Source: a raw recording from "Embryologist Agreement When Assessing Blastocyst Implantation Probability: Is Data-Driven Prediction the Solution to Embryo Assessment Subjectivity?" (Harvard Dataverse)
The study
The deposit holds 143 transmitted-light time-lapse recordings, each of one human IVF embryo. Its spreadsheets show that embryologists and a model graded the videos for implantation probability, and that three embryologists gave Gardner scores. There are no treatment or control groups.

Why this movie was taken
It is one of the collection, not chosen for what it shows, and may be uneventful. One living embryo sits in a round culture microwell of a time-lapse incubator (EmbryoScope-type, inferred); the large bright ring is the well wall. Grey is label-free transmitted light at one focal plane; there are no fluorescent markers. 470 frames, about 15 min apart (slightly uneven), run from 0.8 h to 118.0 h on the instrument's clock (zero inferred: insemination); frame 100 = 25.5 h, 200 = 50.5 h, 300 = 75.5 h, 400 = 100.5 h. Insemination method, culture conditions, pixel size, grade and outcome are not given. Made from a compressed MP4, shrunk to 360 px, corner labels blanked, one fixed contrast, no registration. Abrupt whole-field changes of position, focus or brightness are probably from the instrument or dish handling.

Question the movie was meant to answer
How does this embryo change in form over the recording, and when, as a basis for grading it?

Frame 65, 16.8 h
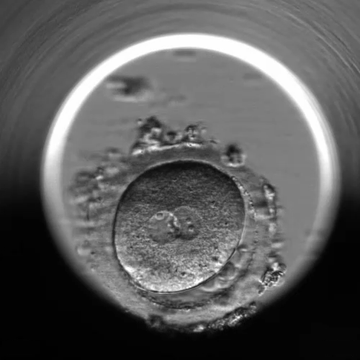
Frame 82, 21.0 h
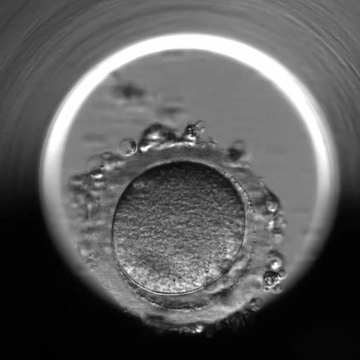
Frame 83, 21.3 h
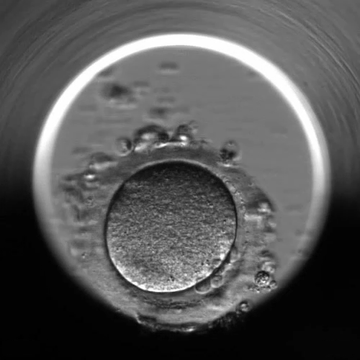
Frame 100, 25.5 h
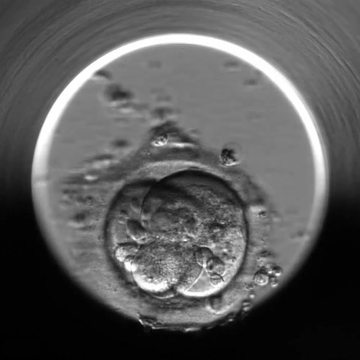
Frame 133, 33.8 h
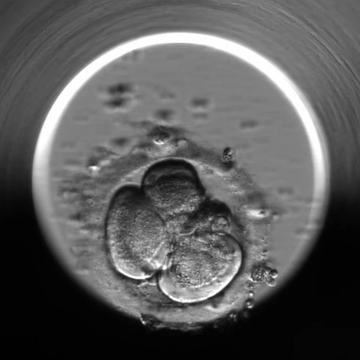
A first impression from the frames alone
Extra partitions after first cleavage resolve into a two-cell form. At 24.0-27.5 h the embryo shows several unequal compartments, overlapping membrane arcs and small bodies. By 30.8 h it is two smooth blastomeres with few visible fragments, and the next round comes about 10-11 h after first cleavage, as in a normal cycle. This fits transient pseudo-furrows, fragment reabsorption or re-fusion of daughter cells. Re-fusion could leave a binucleate or tetraploid blastomere that still ends in a blastocyst. Overlap in one plane remains a serious alternative.

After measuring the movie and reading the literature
Two-cell embryo rolls, sheds blobs, then settles
After its first division this one human embryo spends about six hours with its two cells first swinging round and then budding and rippling, so that it looks as if it had more than two cells, before it settles into a calm two-cell form; this kind of restlessness is already catalogued in IVF embryos.

Limits first. No focal stack, membrane label or DNA label exists here, so cell number at the busiest frames and nuclei per cell cannot be tested. This is one event in one embryo.

What is seen. The zygote is smooth until frame 87, elongates at 88, and by frame 89 (22.8 h) is two clean overlapping cells. The complexity follows a completed first cleavage. Small bodies bud along the new furrow at frames 90-93. At 96-100 the lower pole of the left cell looks pinched off. At 101-105 a transverse line with bodies at both ends crosses the embryo. By 112-116 two smooth cells lie side by side. The observation is real.

Overlap or more? In polar maps of every frame from 89 to 130, the same two notches or arc crossings can be followed in 42 of 42, although one is shallow at 97 and 100-103 (by eye). They turn about 60 degrees by frame 101. This is a two-cell interface rolling inside the zona, and overlap at one focal plane creates much of the compartment look. But turning then stops while change continues to frame 111, and dents at 96-100 and 104-108 need surface ruffling or a regressing pseudo-furrow (inference). Registered image change stays raised for 6.0 h with no matching stage shift. The second division comes about 10.75 h after the first; the larger right cell gives two main daughters.

What is not supported. No separate third cell was followed into a fusion, so re-fusion and tetraploidy have no positive evidence, though neither is excluded. Reabsorption is unproven: bodies show through the right cell at 112-130 and free fragments are there at 133-160, but tracking could not prove they are the same. A texture measure of partitions failed to separate the busy and calm phases.

Other embryos. Related movement occurs in 2 of 3, the multi-compartment look in 0 of 3. At the same threshold they last about 3, 4 and 2.5 h. This movie is longest at every threshold, but total change is close to YCLX_763 and the time to 90% of change does not single it out.

Literature. PMC6521525 is nearest: blastomere rolling followed by fragments, 'twist-and-crumble', in 229 of 966 embryos, mean 5.36 h and 0.523 of the two-cell stage, against 6.0 h and 0.56 here by a different measure. Pseudo-fragmentation, internalised fragments and reverse cleavage are also in print. The record does not mention the event; the source paper was not found.

Verdict: a clear example of a known behaviour. The pseudo-furrow part is plausible but untested; re-fusion is unlikely.

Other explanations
(a) Overlap alone, no membrane activity: explains the crossing arcs but not furrow blebs, moving bodies or extra dents. About 5% as sole cause; a large contributor.
(b) Transient pseudo-furrow of one daughter that regresses without separating: fits the left-cell lower pole at f96-100 and the line at f101-105, and gains some weight because turning has stopped by f101. About 55% as a component, not provable at one plane.
(c) True re-fusion of separated daughters, leaving a binucleate or tetraploid cell: 0 separate third cells followed into a fusion; the compartments appear about 2 h after cleavage, too soon for a normal second mitosis (inference); the right cell later gives two main daughters. But nuclei cannot be counted and separation out of plane cannot be excluded. About 6%.
(d) Fragment reabsorption: cannot tell. Bodies show through the cell at f112-130 and free fragments at f133-160, so much of the apparent loss may be cells spreading over them. About 30% that some are absorbed.
(e) Acquisition or processing artefact: drift, focus jump or splice is unlikely (decorrelation about 0.02 before and after, near-zero shifts, gradual change over 24 frames). But the single projection-like focal plane does create part of the effect: overlapping cells at different depths look like compartments. Compression, the 500 to 360 px reduction and 15 min sampling limit fine membranes and tracking.

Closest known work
Nearest: PMC6521525 (opened): blastomere movement after first cleavage in 966 human embryos, classed as bouncing, wobbling and twist-and-crumble, with durations. Same: rolling with fragment generation, similar duration and fraction of the two-cell stage, blastocysts still form (152 of 229, 66.4%, in that class). Differs: the parts I read do not describe a multi-compartment look or pseudo-furrows in single embryos. What is left as new: at most that descriptive detail, in one embryo.
PMC11092204 (opened by keyword): summarises Van Blerkom's 'pseudo-fragmentation' (fragments no longer detectable later) and Hardarson 2002, internalised fragments in one time-lapsed embryo. Same: transient fragments. Differs: absorption is not shown here.
PMC8836137 (opened by keyword): fragments dynamic, extruded or reabsorbed.
PMC9356443 (opened by keyword): reverse cleavage in 400 of 1,453 blastocysts (25.9% as printed), similar across ploidy groups, defined as refusion of two separate cells before 8 cells. Differs: no separate cell is shown to re-fuse here. Its frequency means re-fusion is not rare in general.
PMC5484709 (abstract only): failed cytokinesis in 1.6% of normal human embryos; different, as cytokinesis succeeds here.

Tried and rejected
High-frequency texture energy as a partition measure: stayed 0.12-0.16 from f89 to f130 and did not separate the complex from the calm phase. This counts against any claim that partitions were quantified; they are judged by eye.
Template matching of fragments: one ring template scored above null even where it matched cell edges, and the other two mostly stayed at or below null, so it gives no proof that fragments persist as the same bodies.
Angular kymograph of the outline: too blurred to date the notches; polar maps were read by eye.
Time to 90% of summed change: does not make this movie the longest.
Keyword search of PMC4831697 for reverse cleavage: no match.

